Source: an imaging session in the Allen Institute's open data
# The neuron that kept firing while the mouse drank

When this mouse began to drink, most of the cells recorded in its motor cortex nearly stopped. Their bursts of activity fell by four fifths, stayed down for the two seconds or so of licking, and then returned, some cells early and some late. One conspicuous exception was the neuron that had been wired to deliver the water. It burst during drinking, during trials and between trials at much the same rate, with little regard to its neighbours.

That steadiness won the mouse 47 rewards in a row, from the very first trial, with no visible learning curve. It also held up the next trial again and again. Then, after a quarter of an hour, the neuron and most of its neighbours went quiet and the rewards almost ceased. The session shows a cell that was largely independent of the sampled circuit from second to second, yet shared its fate in the end.

## The circuit and the task

The cells lie about 125 µm deep in primary motor cortex, in upper layer 2/3, of a seven-month-old female mouse. Excitatory neurons carried the calcium indicator GCaMP6s and were imaged with a two-photon microscope. The experimenter picked 23 spots. Twenty-two behaved as distinct active cells. The other was bright but essentially inactive, which makes it a useful witness to optical changes.

One cell, the conditioned neuron, controlled a water spout. At the start of a trial the spout withdrew and a tone sounded. Whenever the cell's fluorescence exceeded a fixed threshold, the spout stepped closer, faster for brighter signals. The threshold was low enough that the cell exceeded it nearly half the time at rest. If the spout travelled 6 mm within ten seconds, a lick released water. After a reward, the next trial was held back until the cell had dropped below threshold, and began about two seconds later. There were 98 trials in 19 minutes, with about three minutes of rest recorded before and after.

In other work with this task, mice typically raise the conditioned neuron's activity over tens of trials, while most surrounding cells change little (Daie and colleagues, 2026, bioRxiv preprint). How much training this mouse had already received is not recorded here.

Below, a "burst" is a fast rise in calcium well above the noise, probably several spikes. Single spikes may be missed. A ΔF/F of 1 means that fluorescence rose by the cell's baseline brightness. Small displacements of the brain serve as a rough sign of body movement. Unless stated otherwise, results concern the first 77 trials, before performance collapsed.

## Drinking silences most of the cells

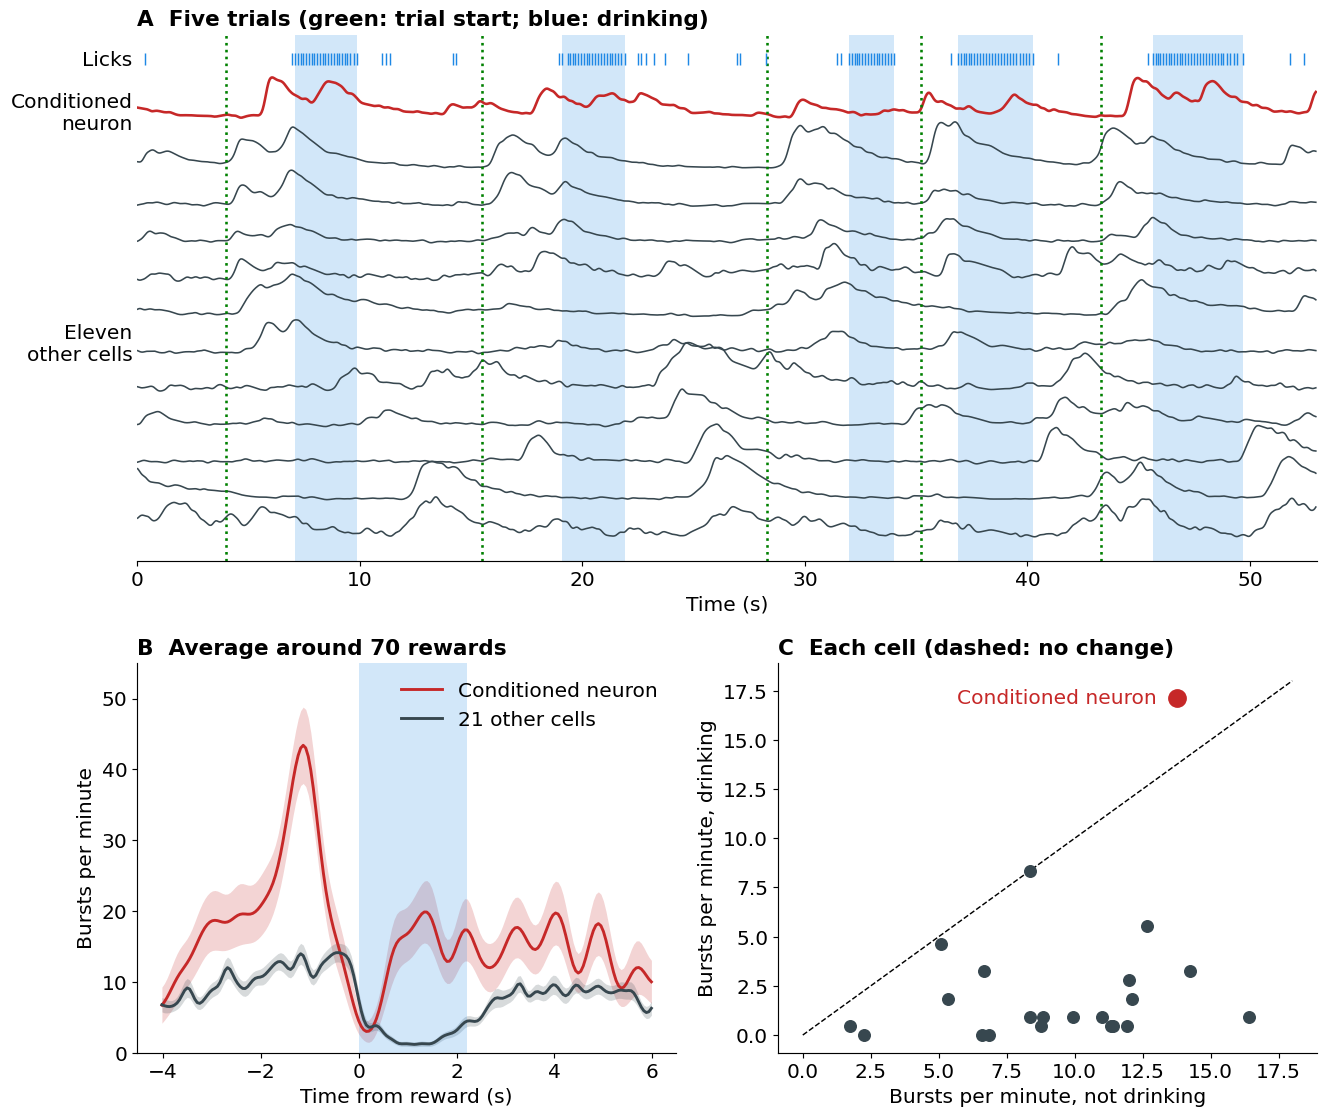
As the spout approached, the 21 other cells were at their busiest, averaging about 13 bursts per minute each. Their rate fell by more than half within 0.2 s of the rewarded lick and reached about one per minute a second later. From half a second into a drink until its last lick, they averaged 1.8 bursts per minute, against 9.1 when the mouse was not drinking. Eighteen of the 21 were suppressed beyond what randomly shifted drinking times produced, while two were barely affected. Thirteen burst no more than twice in a total of 130 s of drinking.

The conditioned neuron paused for about half a second and then carried on. It produced 17 bursts per minute during the same stretches of drinking, against 14 otherwise, twice the drinking rate of any other cell. Its bursts were about a third smaller than during trials, so it may not have escaped entirely. Its tall peak a second before reward is no evidence of anticipation, because a burst is what brings the spout in.

Licking moves the brain, and the inactive spot did dim by about 8% during drinks. But that is far too little to hide bursts that multiply a cell's brightness several times. The suppressed cells faded smoothly, as calcium does when firing stops, while the conditioned neuron flashed in the same images.

Water may not be needed for the effect. In 16 short runs of unrewarded licking, the other cells' rate was also halved relative to the surrounding waiting time. The conditioned neuron burst only once in those 17 s, so it is not simply a licking cell.

Stillness explains only part of the silence. Sizeable brain displacements occupied 25% of the time during trials and only 2% during drinks. Outside drinks, the cells burst about 11 times per minute around movements and 7 when the brain was still. But in still moments within drinks they burst only twice per minute. Something about drinking itself probably lowers their drive, either a change of posture or inhibition from circuits that control the mouth. Calcium signals cannot distinguish inhibition from a loss of excitation.

## The conditioned neuron wins by being busy

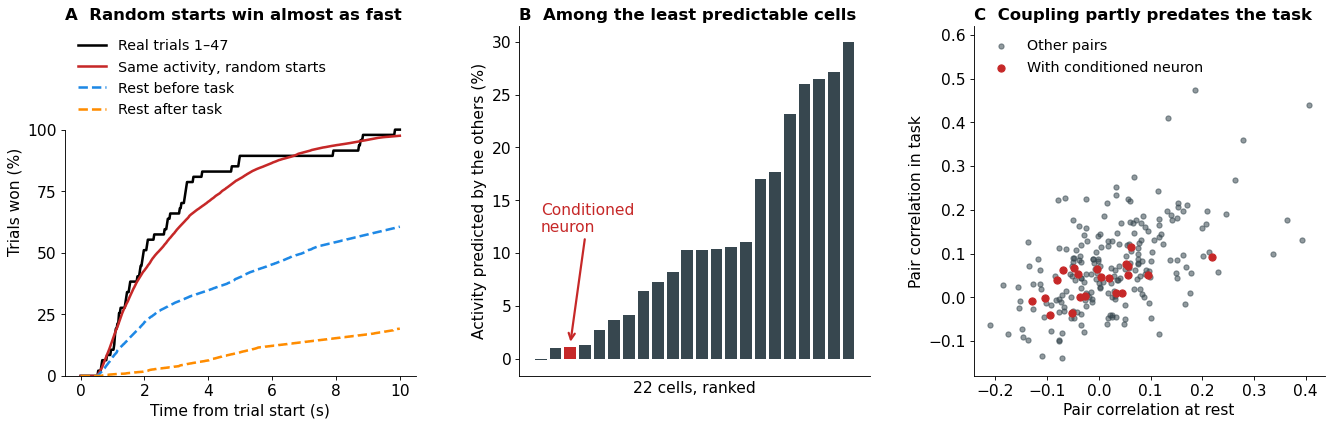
The conditioned neuron did not need to time its bursts. During the first 47 trials it was above threshold 77% of the time. It burst 14.4 times per minute in the first ten trials and 14.3 in the next 37. The spout arrived after a median of 1.6 s in the first ten of these trials and 2.5 s in the last ten, so there was no speeding up.

The rule linking cell to spout can be replayed on any stretch of activity. Applied at the true trial starts, it reproduces 95 of the 98 outcomes. Applied at random moments during the winning streak, it wins 98% of imaginary trials, in a median of 2.3 s. The real trials took 2.0 s (panel A). Knowing when a trial had begun was worth very little.

Even the cell's resting activity before the task would have won 61% of trials. The task did seem to add something. The cell rose from about 10 bursts per minute at rest to between 14 and 15, while its neighbours fell from about 10 to 8. Only one other cell gained more in mean brightness. This could be very fast learning, a habit from earlier days, or an effect of engagement. It could also be partly chance, since the second half of that brief rest would already have won 80% of trials.

The same persistence had a cost, which the mouse never reduced. After a reward, the apparatus waited at least 1.4 s, and then for as long as the cell's slowly fading signal stayed above threshold. This clearance took a median of 4.8 s, and once 28 s. After 30 of the 74 rewards the neuron burst again within two seconds, and clearance then took a median of 6.9 s, compared with 3.4 s otherwise. During the winning streak, 57% of all time passed between a reward and that clearance, drinking included. The delay showed no trend across the session. A plausible reason is that a cell which is nearly always active gives the brain little contrast to learn from: almost anything the mouse does is followed by water.

The neuron was also among the most independent cells. The others together predicted only 1% of its rapid fluctuations in held-out stretches of the recording. For a typical neighbour the figure was about 10%, and for the best predicted about 30% (panel B). The conditioned neuron's strongest correlation with any cell was 0.11. Three other cells were about as independent. One of them produced about a hundred bursts during the task with no detectable relation to trial starts, drinking, the end of drinking or twitches of the body.

Part of this arrangement was there before the first trial. Pairs of cells that fluctuated together at rest tended to do so in the task, with a correlation of 0.53 across 231 pairs (panel C). Shuffling cell identities rarely gave more than 0.14. The resemblance remained at 0.41 after allowing for brain motion and for the signal shared by all cells. The most tightly coupled resting pair had a correlation of about 0.4 in both conditions, and both its members responded strongly at trial starts. The next three pairs, however, fell below 0.2 in the task. The conditioned neuron's average correlation with the others was already about zero at rest, though a typical cell's was only 0.03.

The task therefore seems to have drawn partly on existing groups, and the conditioned neuron belonged to none of those sampled. Shared inputs or local connections probably define these groups, although stray light shared by nearby cells could contribute. Selection may explain part of the neuron's independence. Experimenters using this task deliberately choose active cells with weak responses to the trial start (Daie and colleagues). The neuron may also have close partners among the hundreds of nearby cells that were not traced.

## The neighbours follow what the mouse is doing

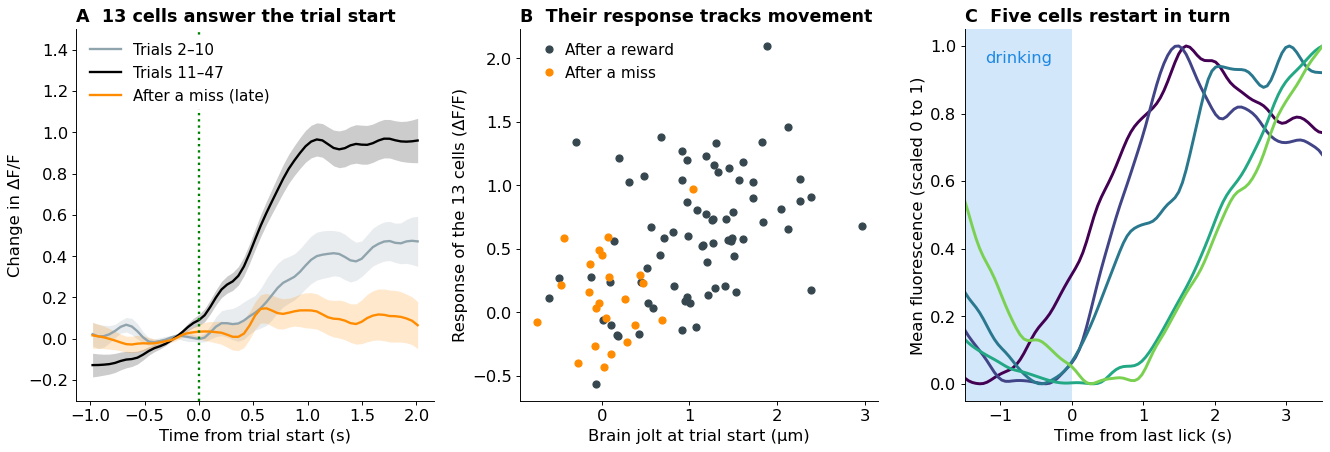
Thirteen of the 22 cells brightened reliably when a trial began. The seven strongest reached half their rise between 0.4 and 0.9 s after the spout started to withdraw. Three responded by about 1 ΔF/F or more, while the weakest responses were small enough to be stray light from surrounding tissue. One other cell dimmed. The conditioned neuron's change, about 0.3, was not distinguishable from chance.

Movement accompanied the response. The brain jolted by about 1.5 µm, peaking 0.2 s after the withdrawal began, ahead of most of the slow calcium rise. Among trials following a reward, in which the spout always made much the same retreat, larger jolts went with larger responses (panel B). The rank correlation was 0.41, or about 0.3 after allowing for time in the session. The calcium signals outlasted the jolts by seconds, so they were not just the image shifting. Nor would any movement do: isolated twitches well clear of a trial were followed by only 10 to 20% of the trial-start response, little more than at comparable moments without a twitch.

The tone alone hardly moved the mouse. After a miss, the spout was usually still far away and had hardly any distance to retreat. The tone sounded as usual, but the jolt was nearly absent and the cells' response was only 0.13. This suggests that the departing spout provokes a movement, and that the cells take part in it or sense the spout leaving. However, misses came late, when all responses were weakening. After allowing for that, the loss of the jolt remained clear but the loss of the neural response did not.

Unlike the conditioned neuron's burst rate, this response grew early in the session, from 0.32 in trials 2–10 to 0.85 in trials 11–47 (panel A). The image was re-centred around trial 11, but individual bursts grew by less than a tenth, so better focus is an unlikely cause. The jolt grew too, less consistently, from about 0.7 to 1.3 µm. Over the next 30 trials the response fell back by more than half.

During the streak, stronger responses did not bring the spout in sooner (rank correlation −0.07). Across all 77 trials they did go with faster success (−0.31), partly because response and performance faded together. My guess is that the mouse settled into a routine movement that happened to be followed by water without causing it. A rise and fall in arousal would fit as well.

A largely different set of five cells marked the end of drinking. They came on in a staggered order, reaching half their rise 0.4, 0.7, 1.2, 2.1 and 2.2 s after the last lick (panel C). The first began rising before licking had stopped, and the last two were effectively tied. These times come from 38 rewards followed by a long wait, so the next trial cannot have triggered them.

The order was loose on single occasions. Each of the first two cells preceded the fourth in at least three quarters of the drinks after which both fired. Cells adjacent in the order kept their places only about 60% of the time. In two cells, an extra second of drinking delayed the burst by 0.7 to 0.9 s, as expected if they follow the end of licking rather than a clock started by the reward. Only one of those relations survived allowing for time in the session, and the other three cells were inconclusive.

This looks more like cells attached to successive stages of behaviour than like a rigid chain of one cell exciting the next. The early ones might accompany closing the mouth or resettling the body. The two late ones climbed for several seconds as the mouse waited. They may resemble the cells active before trial onset whose connections changed most during learning in the study by Daie and colleagues. Nothing here tests their connections.

## The whole patch winds down

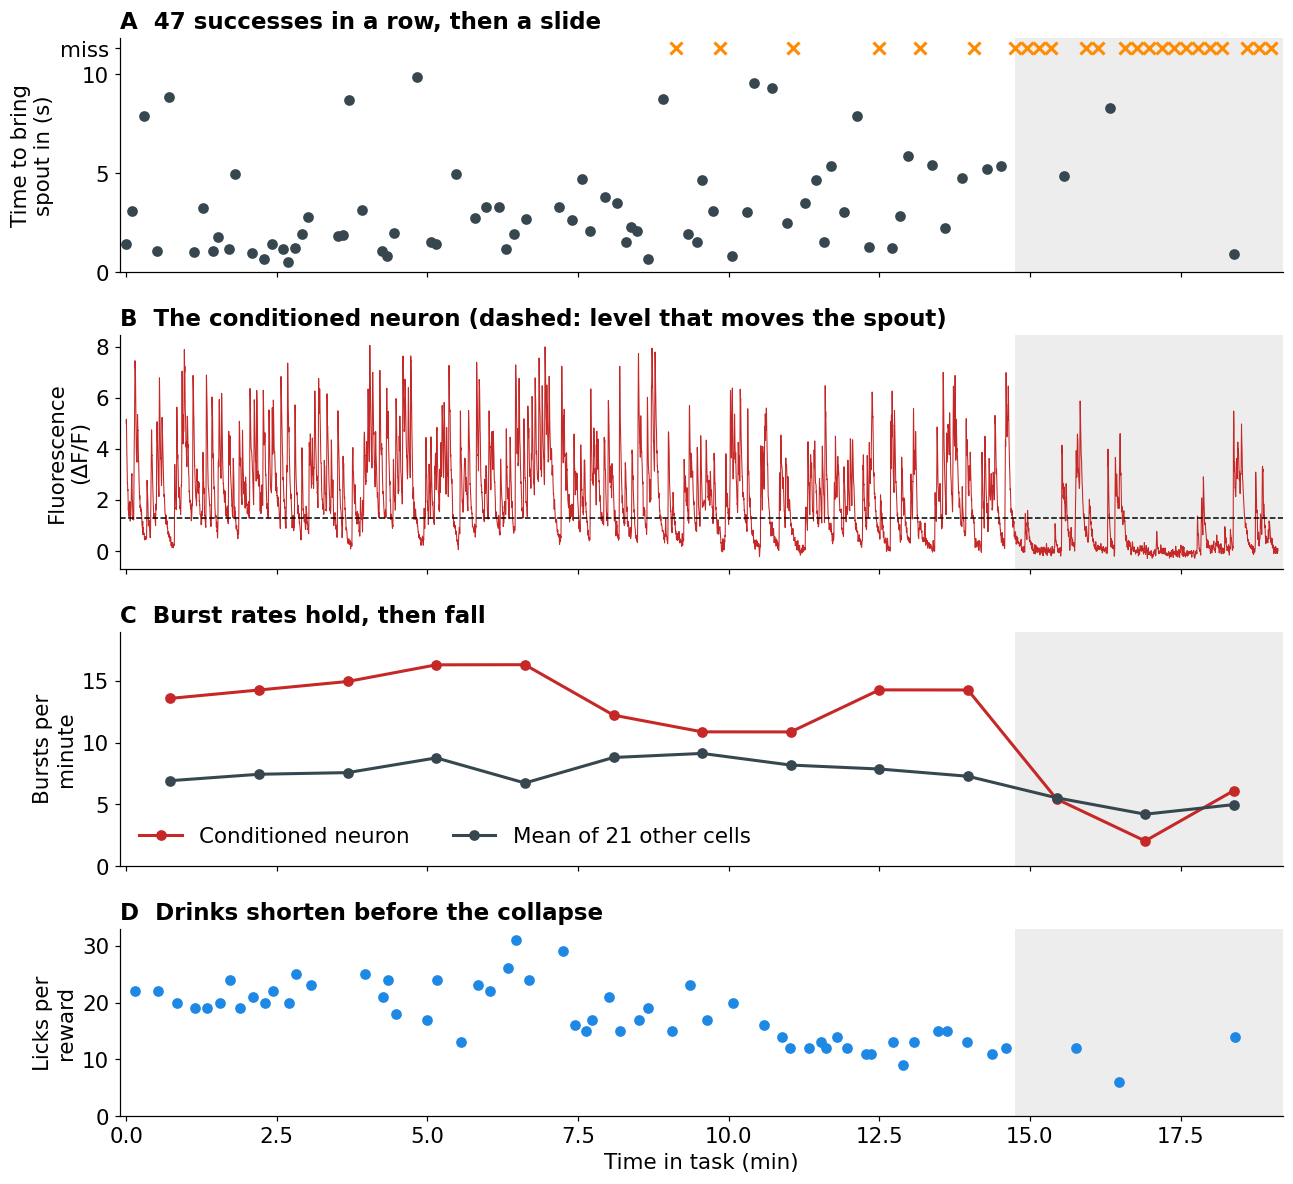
The mouse won all of the first 47 trials, 24 of the next 30, and only 3 of the last 21 (shaded). The threshold and the spout's step size never changed. What changed was the conditioned neuron, whose time above threshold fell from 77% to 58% to 17%.

Drinks shortened minutes before the collapse, though mostly after the first misses. The mouse took a median of 21 licks per reward during the streak and 13 in the middle period, when it was still winning most trials and the other cells' average burst rate had not fallen. In the final period, sizeable brain displacements occupied less than 4% of the time, down from 14% during the streak. On one late success the spout sat within reach for almost eight seconds before the mouse licked. Its usual delay was a tenth of a second.

At about 15 minutes, activity dropped across the circuit. Eighteen of the 22 cells burst less often than before. The neighbours went from 7.9 to 4.9 bursts per minute and the conditioned neuron from 13.8 to 4.6. Its typical burst was little more than half its early size, and it once went 78 s without one, whereas its longest gap during the streak had been 13 s. Twice, the neuron and its neighbours partly revived together. The quiet persisted into the final rest. There the neighbours burst 4 times per minute, compared with 10 in the first rest, and the conditioned neuron would have won only 20% of trials. Being without a task therefore does not account for the quiet. The animal's state had probably changed between the two rests.

Fading or loss of focus is an unlikely main cause. The inactive spot changed by less than 1% across the collapse, and the conditioned neuron's largest late bursts still reached three quarters of its earlier peak brightness. The milder decline in the middle period is less secure, because the image was re-centred again near the tenth minute and the inactive spot brightened by about a quarter around then.

One cell ran against the trend. It was active in both rests, almost silent during the streak at 0.3 bursts per minute, and active again at about 4 per minute afterwards. It may be a cell that engagement suppresses. But its large bursts returned only after that re-centring, and it was active in just those periods when the inactive spot was brightest, so it may simply have slipped out of focus and back.

The most probable mechanism for the collapse is waning thirst followed by a drop in arousal, which would withdraw excitation from many cortical cells at once. Mice are known to switch into disengaged states that can be predicted from pupil size and movement (Hulsey and colleagues, 2024, Cell Reports). Neither thirst nor pupil size was measured in these data. The task could also deepen such a decline, since a quieter neuron earns fewer rewards and fewer rewards leave less to rouse the mouse.

## What the session says about the circuit

In this small, hand-picked sample from one mouse, upper-layer motor cortex was organised on two time scales. Over seconds, most cells followed a cycle of moving, drinking and resettling, with partnerships that were partly present at rest. The conditioned neuron stood mostly outside that cycle. Over minutes, it declined with the others as the mouse apparently lost interest. Only then did it track them: its half-minute burst rate had a correlation of about 0.8 with theirs during the collapse, and −0.2 before.

My reading is that the conditioned neuron depended on the same wakeful, engaged state as its neighbours but took its fast input from elsewhere. With a threshold low enough for its ordinary bursts to cross, that state was sufficient to earn water. A perfect run of rewards from a single neuron need not mean that the animal has learned when to fire it.

